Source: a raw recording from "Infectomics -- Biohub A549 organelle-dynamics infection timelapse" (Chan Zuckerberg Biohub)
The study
Live A549 human lung adenocarcinoma cells carrying a fluorescent organelle reporter are filmed in 3D over time on Mantis, a combined label-free and light-sheet microscope, to follow organelles with and without Zika or dengue virus. With this marker, the listed conditions are uninfected control (12 fields, wells B1 and B4) and dengue virus at MOI 5 (12 fields, wells B2 and C4).

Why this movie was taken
It is one field of the uninfected control, well B1, with no virus or vehicle added; it was not chosen for what it shows. Top panel: fluorescence, green = SEC61B (endoplasmic reticulum). A viral sensor (magenta) is listed, but this well has only background there, so its cells appear to lack it. Bottom panel: label-free phase of the same field, one plane. 50 frames, 26.6 min apart, from 3.5 to 25.24 h after the plate's other wells were infected (taking the archive's time as the first frame); 0.182 µm per pixel. Fluorescence is a projection that may not span the cells' whole depth, reduced in size, gamma 0.7, fixed contrast; the brightest parts can saturate. Bleaching, drift and focus are uncorrected. Fields of one well can overlap.

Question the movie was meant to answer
How do the endoplasmic reticulum and the form and behaviour of uninfected cells look over about 22 h, as a baseline for infected wells?

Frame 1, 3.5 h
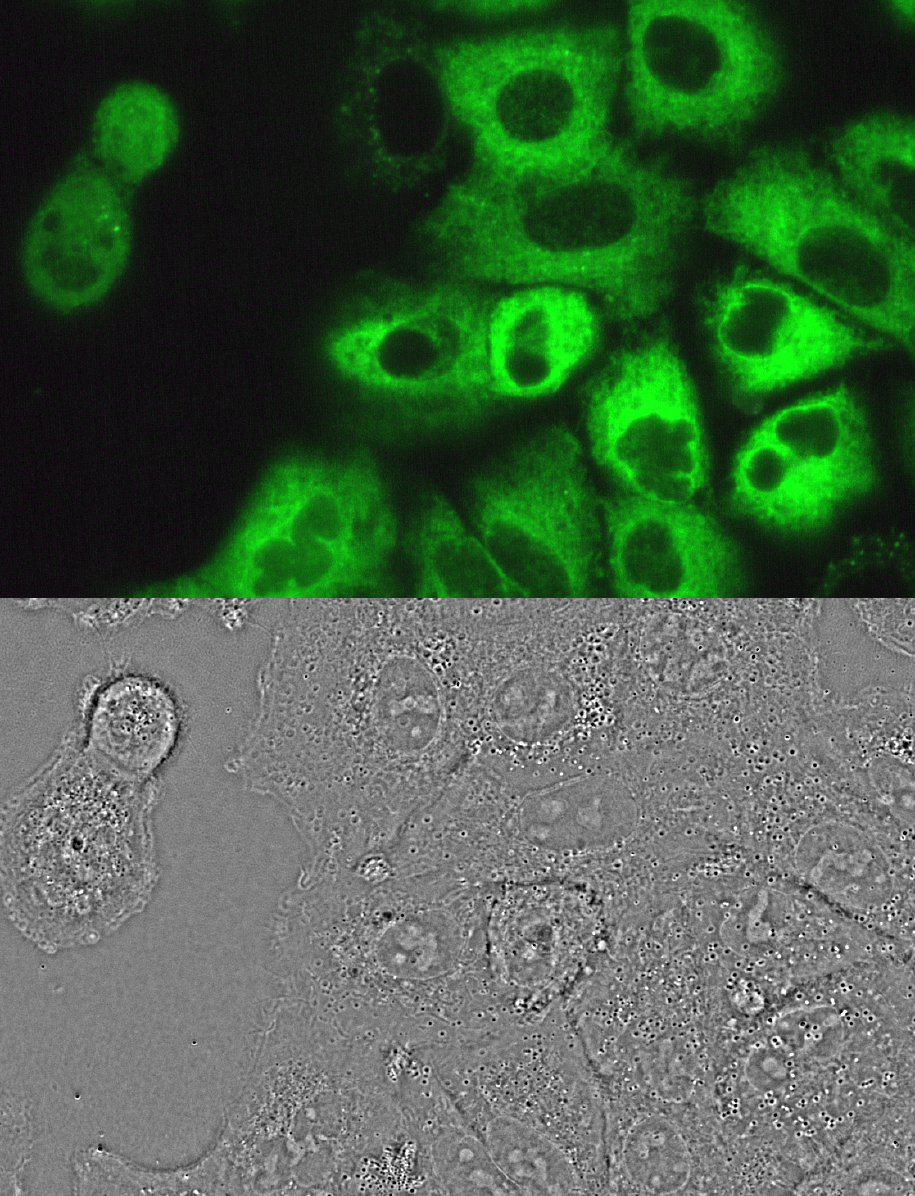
These are A549 cells, a lung adenocarcinoma line, growing as an epithelial sheet with a free edge facing bare substrate. SEC61B is a subunit of the translocon, the channel that passes new secretory and membrane proteins into the endoplasmic reticulum (ER), so the reporter outlines the ER and the nuclear envelope continuous with it. Dengue virus replicates on remodelled ER membranes, so this uninfected well asks how much the ER and cell form vary without virus.

The sheet looks alive and well spread: ER fills the cytoplasm, densest around the nuclei and thinning outward, while phase shows nucleoli, many granules or droplets (probably lipid droplets and lysosome-related vesicles) and thin lamellae at the free edge. Individual tubules are not resolved. Reporter level differs greatly between neighbours, and one flat edge cell has only puncta around a dark nucleus, so it probably barely expresses SEC61B, the spots perhaps being autofluorescent lysosomes.

Several of the brightest, more compact cells have lobed nuclei or two nuclear compartments, each with nucleoli in one case, so irregular nuclei and dense perinuclear ER already exist without infection. Apart from the sheet, a rounded cell adjoins a spread one; it could be in mitosis, newly divided or poorly attached, which later frames may settle.

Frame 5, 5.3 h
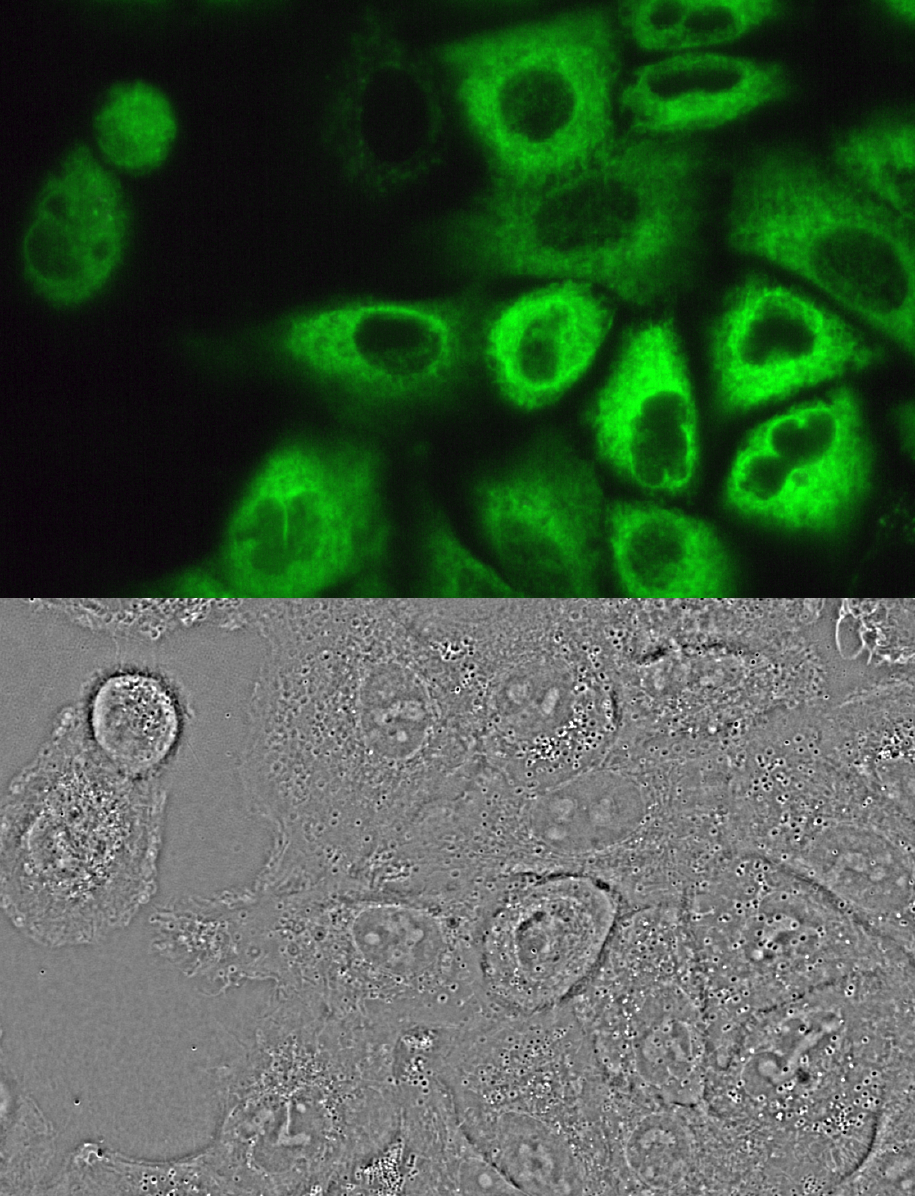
One cell at the top of the sheet completed mitosis within about 1.8 h, showing normal division in this control. Its nuclear outline was indented by 3.9 h. By 4.4 h it had rounded up, with SEC61B-bearing ER around a dark central bar, probably the metaphase plate, from which ER membranes are excluded. By 4.8 h two daughters lay on either side of that plane. Now both are flattening, with ER wrapped around elongated nuclei, so nuclear envelopes have probably re-formed, using ER membrane as in other mammalian cells.

The isolated round cell did not divide and still lacks a plate-like gap. It blebbed strongly at 4.4 h, then smoothed, so weak attachment or stress now seems likelier than ordinary mitosis.

An edge cell drove a long lamella into the bare space, its ER and nucleus elongating along the same axis, suggesting migration. Lobed nuclei persist elsewhere but keep changing outline; one apparent pair of compartments now looks joined, favouring a single lobed nucleus.

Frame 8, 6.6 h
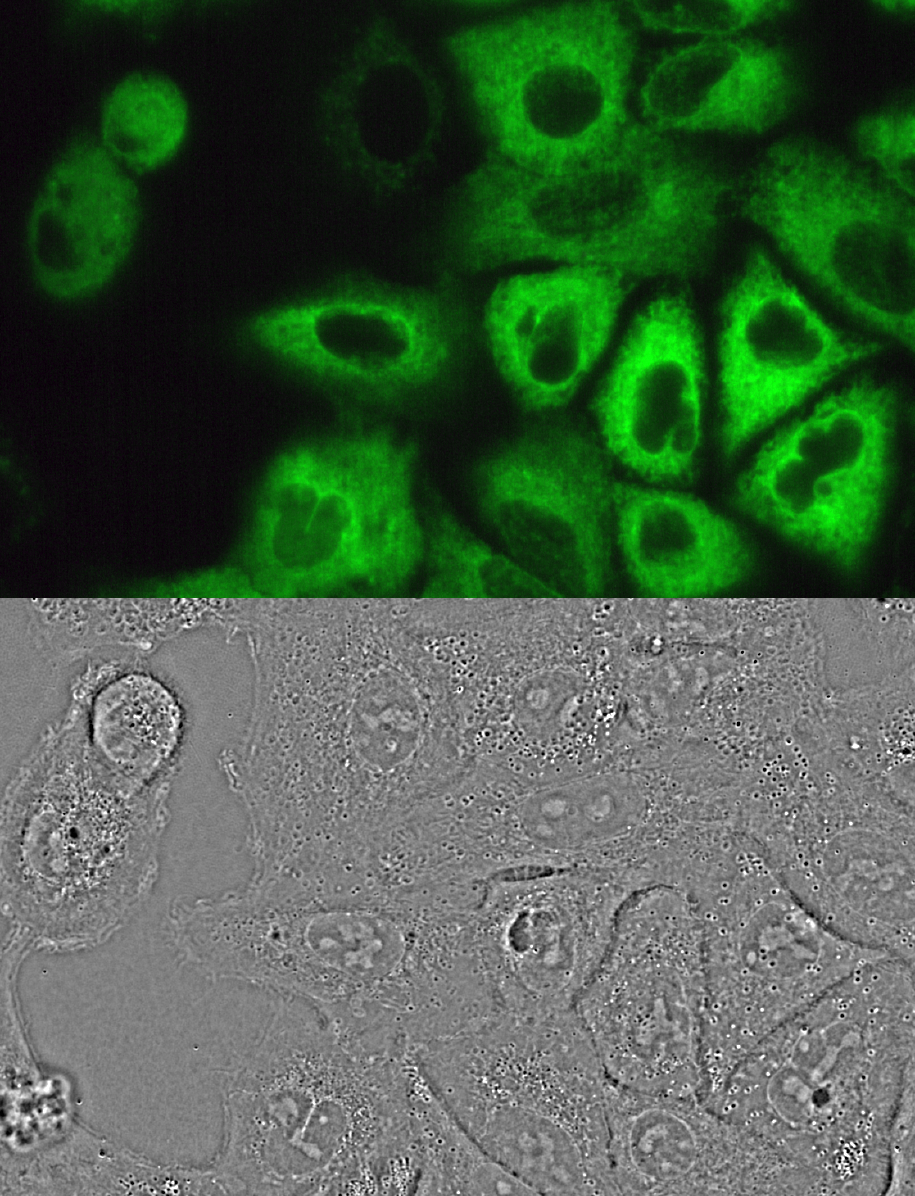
The sheet mostly spreads and shifts position, with no new division visible. The compact bright cell near its centre was rounded until 5.7 h, then flattened by 6.2 h and fits against its neighbours at 6.6 h, suggesting stronger adhesion or relaxed cortical tension. A SEC61B-poor pocket beside its nucleus now coincides with a high-contrast phase structure, probably a vacuole. A small ER-ringed pocket beside another cell's lobed nucleus also overlies a dark phase spot, so not every such compartment need be nuclear.

In the elongated edge cell, the nucleus and dense ER moved outward while the leading tip pulled back slightly, as expected when a migrating cell body catches up with its lamella. The mitotic daughters keep flattening.

The isolated round cell persists undivided. At the field edge, a knobbly, granular mass with little SEC61B signal has replaced the spread margin seen earlier; it may be a blebbing, dying cell or a displaced fragment.

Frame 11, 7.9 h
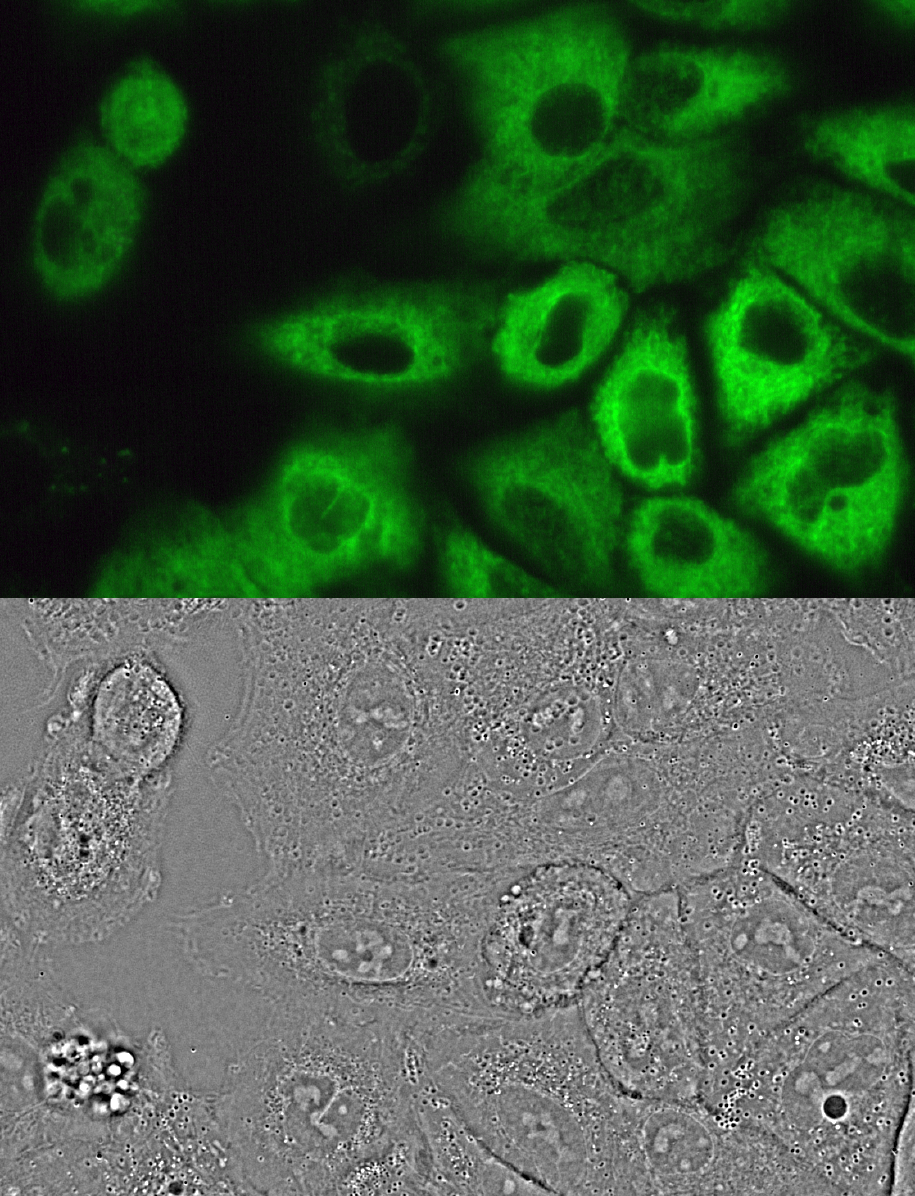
The compact cell near the sheet's centre contracts again, so its earlier flattening did not reflect lasting adhesion. Its vacuole-like pocket shrank from the ER plane by 7.0 h and a steep rounded edge formed by 7.5 h. At 7.9 h its margin is knobbly, suggesting cortical blebbing. SEC61B still rings its nucleus and nucleoli persist, so this is not metaphase; actomyosin contraction or stress is likelier than division, though early mitotic rounding is possible.

The adjoining cell's nucleus broadens and its deep cleft becomes shallower, so this lobed outline can remodel within about an hour. In another bright cell, the ER-ringed pocket stays aligned with a dark sphere that has grown steadily, supporting a vacuole or large lipid droplet rather than a nuclear fragment.

Cells below the free edge extend into the bare gap and narrow it. The granular mass moves inward alongside a spread cell with only SEC61B-channel puncta, so it may be debris carried on or taken up by that cell. The isolated round cell remains undivided.

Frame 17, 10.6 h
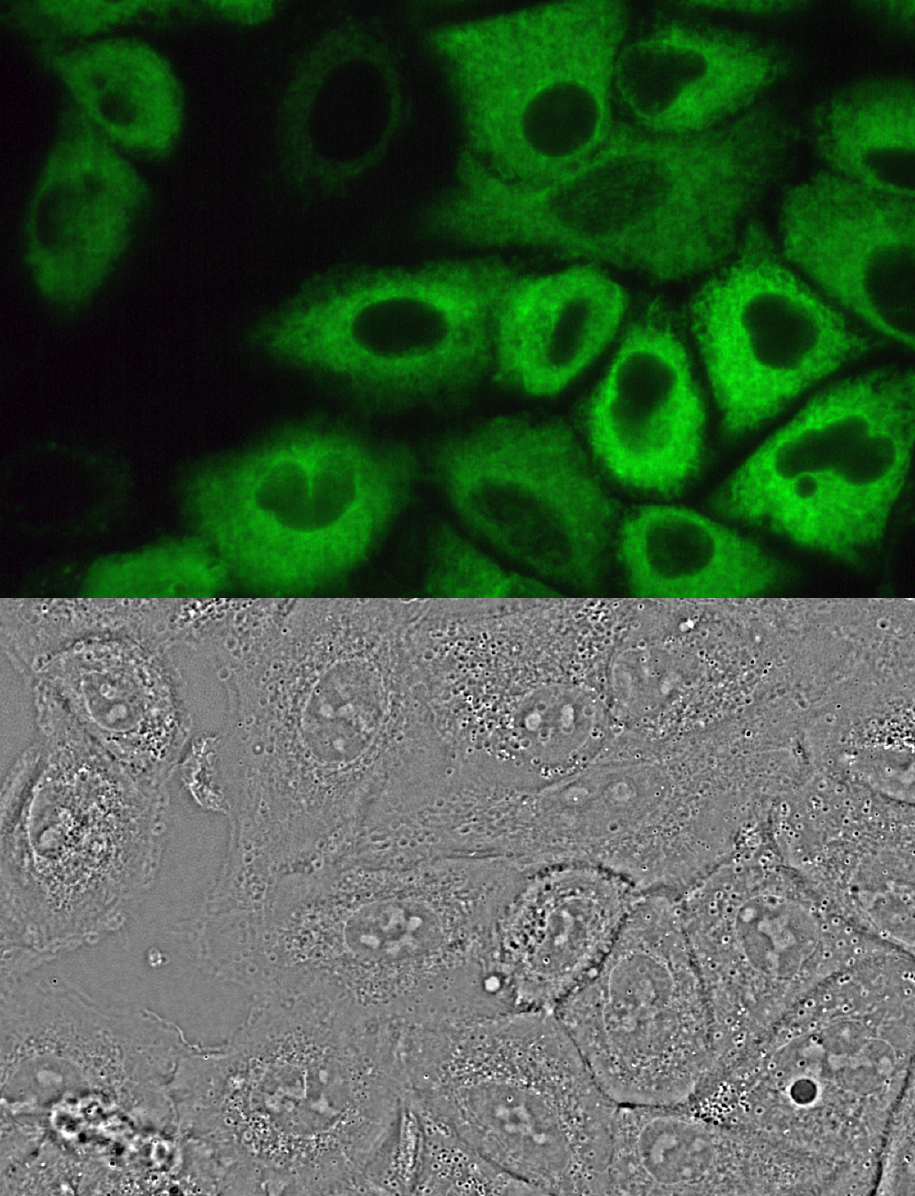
The isolated round cell has re-spread rather than divided. Between 8.4 and 9.3 h it flattened, and by 10.6 h SEC61B-bearing ER surrounds a single nucleus with nucleoli as it lies against its neighbour. It is therefore viable, and its rounding was probably reversible weak attachment or cortical contraction.

The compact cell in the sheet relaxed at 8.8-9.3 h, re-contracted by 9.7-10.2 h and now has a bleb at its margin. Its nucleus and ER ring persist throughout, which argues against mitosis and suggests repeated swings in actomyosin tension or adhesion.

Nuclear shape stays plastic: the adjoining cell's nucleus narrows to a waisted outline, while a cell below the free edge keeps an SEC61B-positive line entering its nucleus, probably a nuclear-envelope fold. The ER-ringed sphere persists beside another lobed nucleus.

The elongated edge cell broadens instead of advancing, while cells below push a ruffled lamella into the gap. The granular mass draws out into a string, consistent with debris being moved or broken up by cells.

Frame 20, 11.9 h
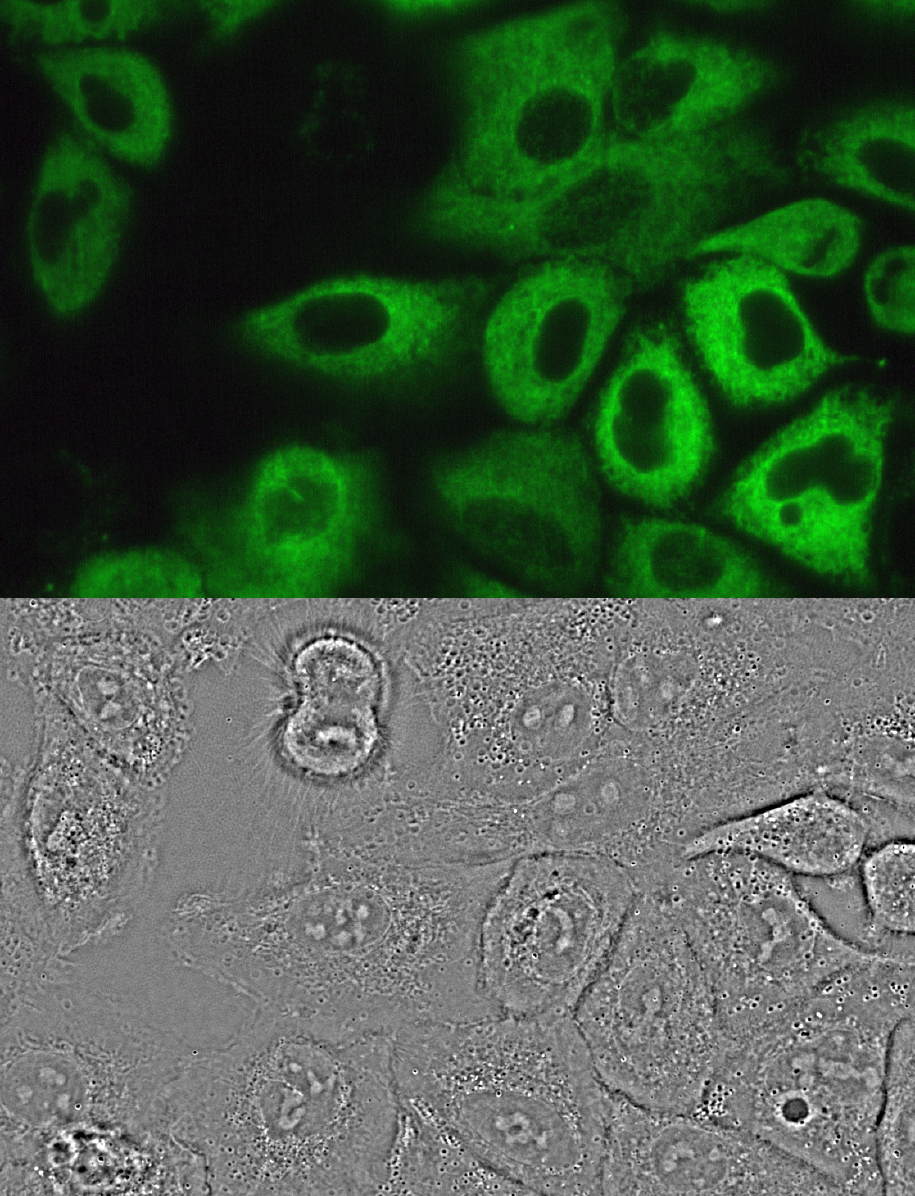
Two cells on opposite sides of the sheet divide in the same interval. A weakly SEC61B-expressing cell at the free edge was flat with clear nucleoli at 11.0 h; at 11.5 h its nucleus was grainy and the nucleoli indistinct, suggesting prophase. By 11.9 h it had rounded and pinched into two joined daughters, so it went from spread to cytokinesis within one 27 min interval. Fine retraction fibres, left attached as the cell margin pulled in, radiate across the newly bared substrate. In other cells such fibres guide re-spreading.

On the opposite side, a well-spread cell partly outside the field lost its distinct nucleoli by 11.0 h. At 11.5 h it had drawn in, leaving a tapered tail and a fringe of retraction fibres, and its smooth nuclear outline had become a jagged zone without SEC61B, probably condensed chromosomes after envelope breakdown. At 11.9 h two smaller cells lie there, a teardrop and a rounded one, each around a narrow SEC61B-poor bar. This is most likely telophase rather than detachment, though the field edge hides part of the event.

The compact cell lost its bleb by 11.0 h and re-spread by 11.9 h, supporting reversible contractility. The lobed nucleus, nuclear fold and ER-ringed sphere persist.

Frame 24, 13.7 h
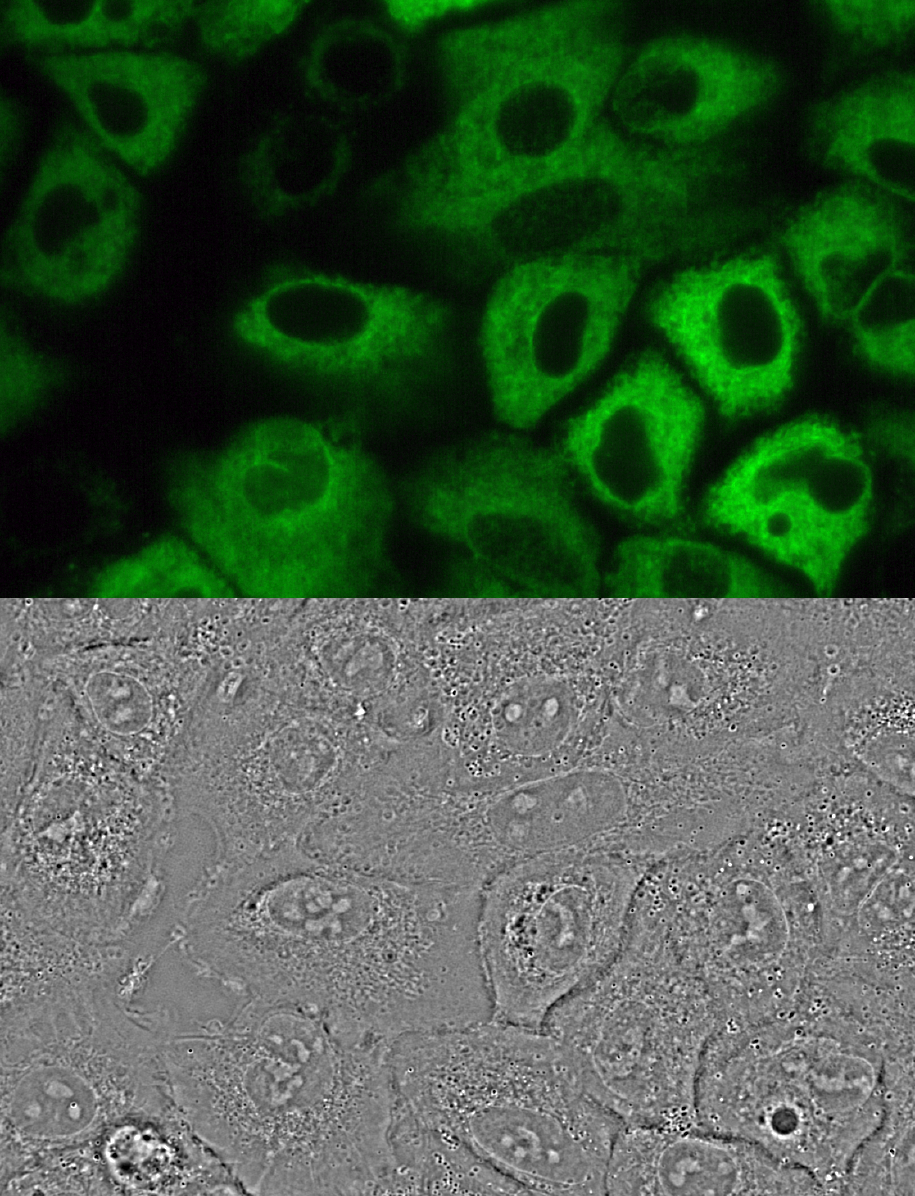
Both pairs of daughters rebuild their nuclei and re-spread. The edge cell's daughters flattened within about half an hour. At 12.4 h each already has a faint SEC61B-channel ring around a separate nucleus; by 13.7 h nucleoli are distinct and broad lamellae cover substrate where the retraction fibres lay, probably using adhesions left along them. The rings suggest low but real reporter expression, although perinuclear autofluorescence could contribute. This spreading, with advance from the opposite bank, nearly closes the gap.

On the other side, the teardrop cell and its rounded neighbour re-spread by 12.4-12.8 h. Their narrow SEC61B-poor bars swell into ER-bounded nuclei that keep enlarging and regain nucleoli, as expected for sisters of one division, and the two then lie tightly together.

One bright cell's nucleus looks pinched into two round lobes at 12.4 h, but is broadly joined by 12.8 h and nearly oval by 13.7 h. This favours one deformable nucleus, although a change in optical section could exaggerate the waist. The sphere is now about 4.5 µm across. The granular mass has drawn together into a compact body at a cell margin.

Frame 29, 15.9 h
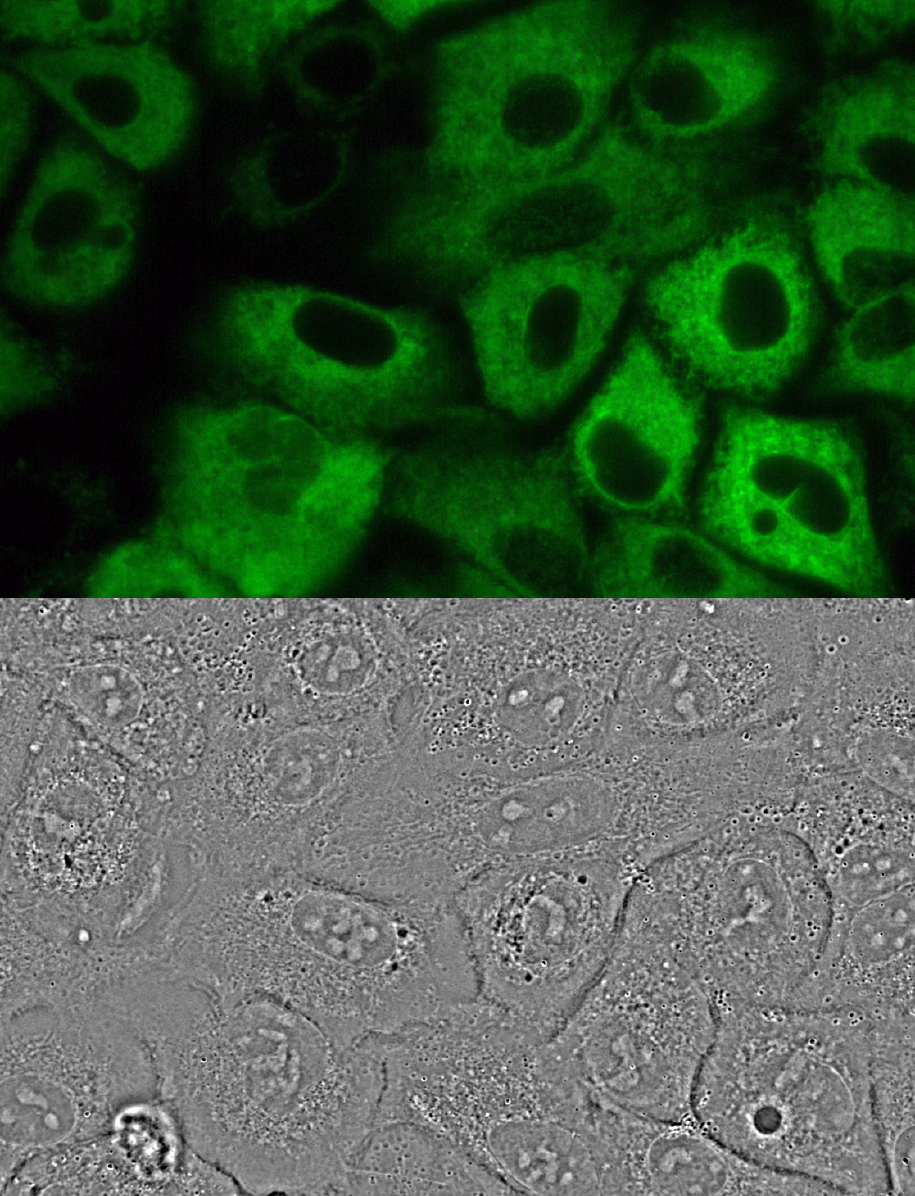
The sheet is closing its last bare gap. Lamellae from both banks now meet or overlap where substrate was exposed at 13.7 h, leaving only debris-like streaks between them, and no division is visible. The compact central cell goes through a milder shape cycle, rounding at 14.1-14.6 h and becoming broader and more angular by 15.9 h, which fits continuing swings in cortical tension or adhesion.

In the cell with the ER-ringed sphere, the cleft in the lobed nucleus has sharpened into a thin SEC61B-positive line extending inward from its concave side. This is probably a nuclear-envelope fold carrying ER-continuous membrane, and the lobes still join beyond it. The sphere persists. The cell with the older fold keeps internal SEC61B lines, while its ER becomes denser on one side of the nucleus.

Flat cells dimmed at 14.6 h and then recovered while taller cells stayed bright, so a focus shift is likelier than ER loss.

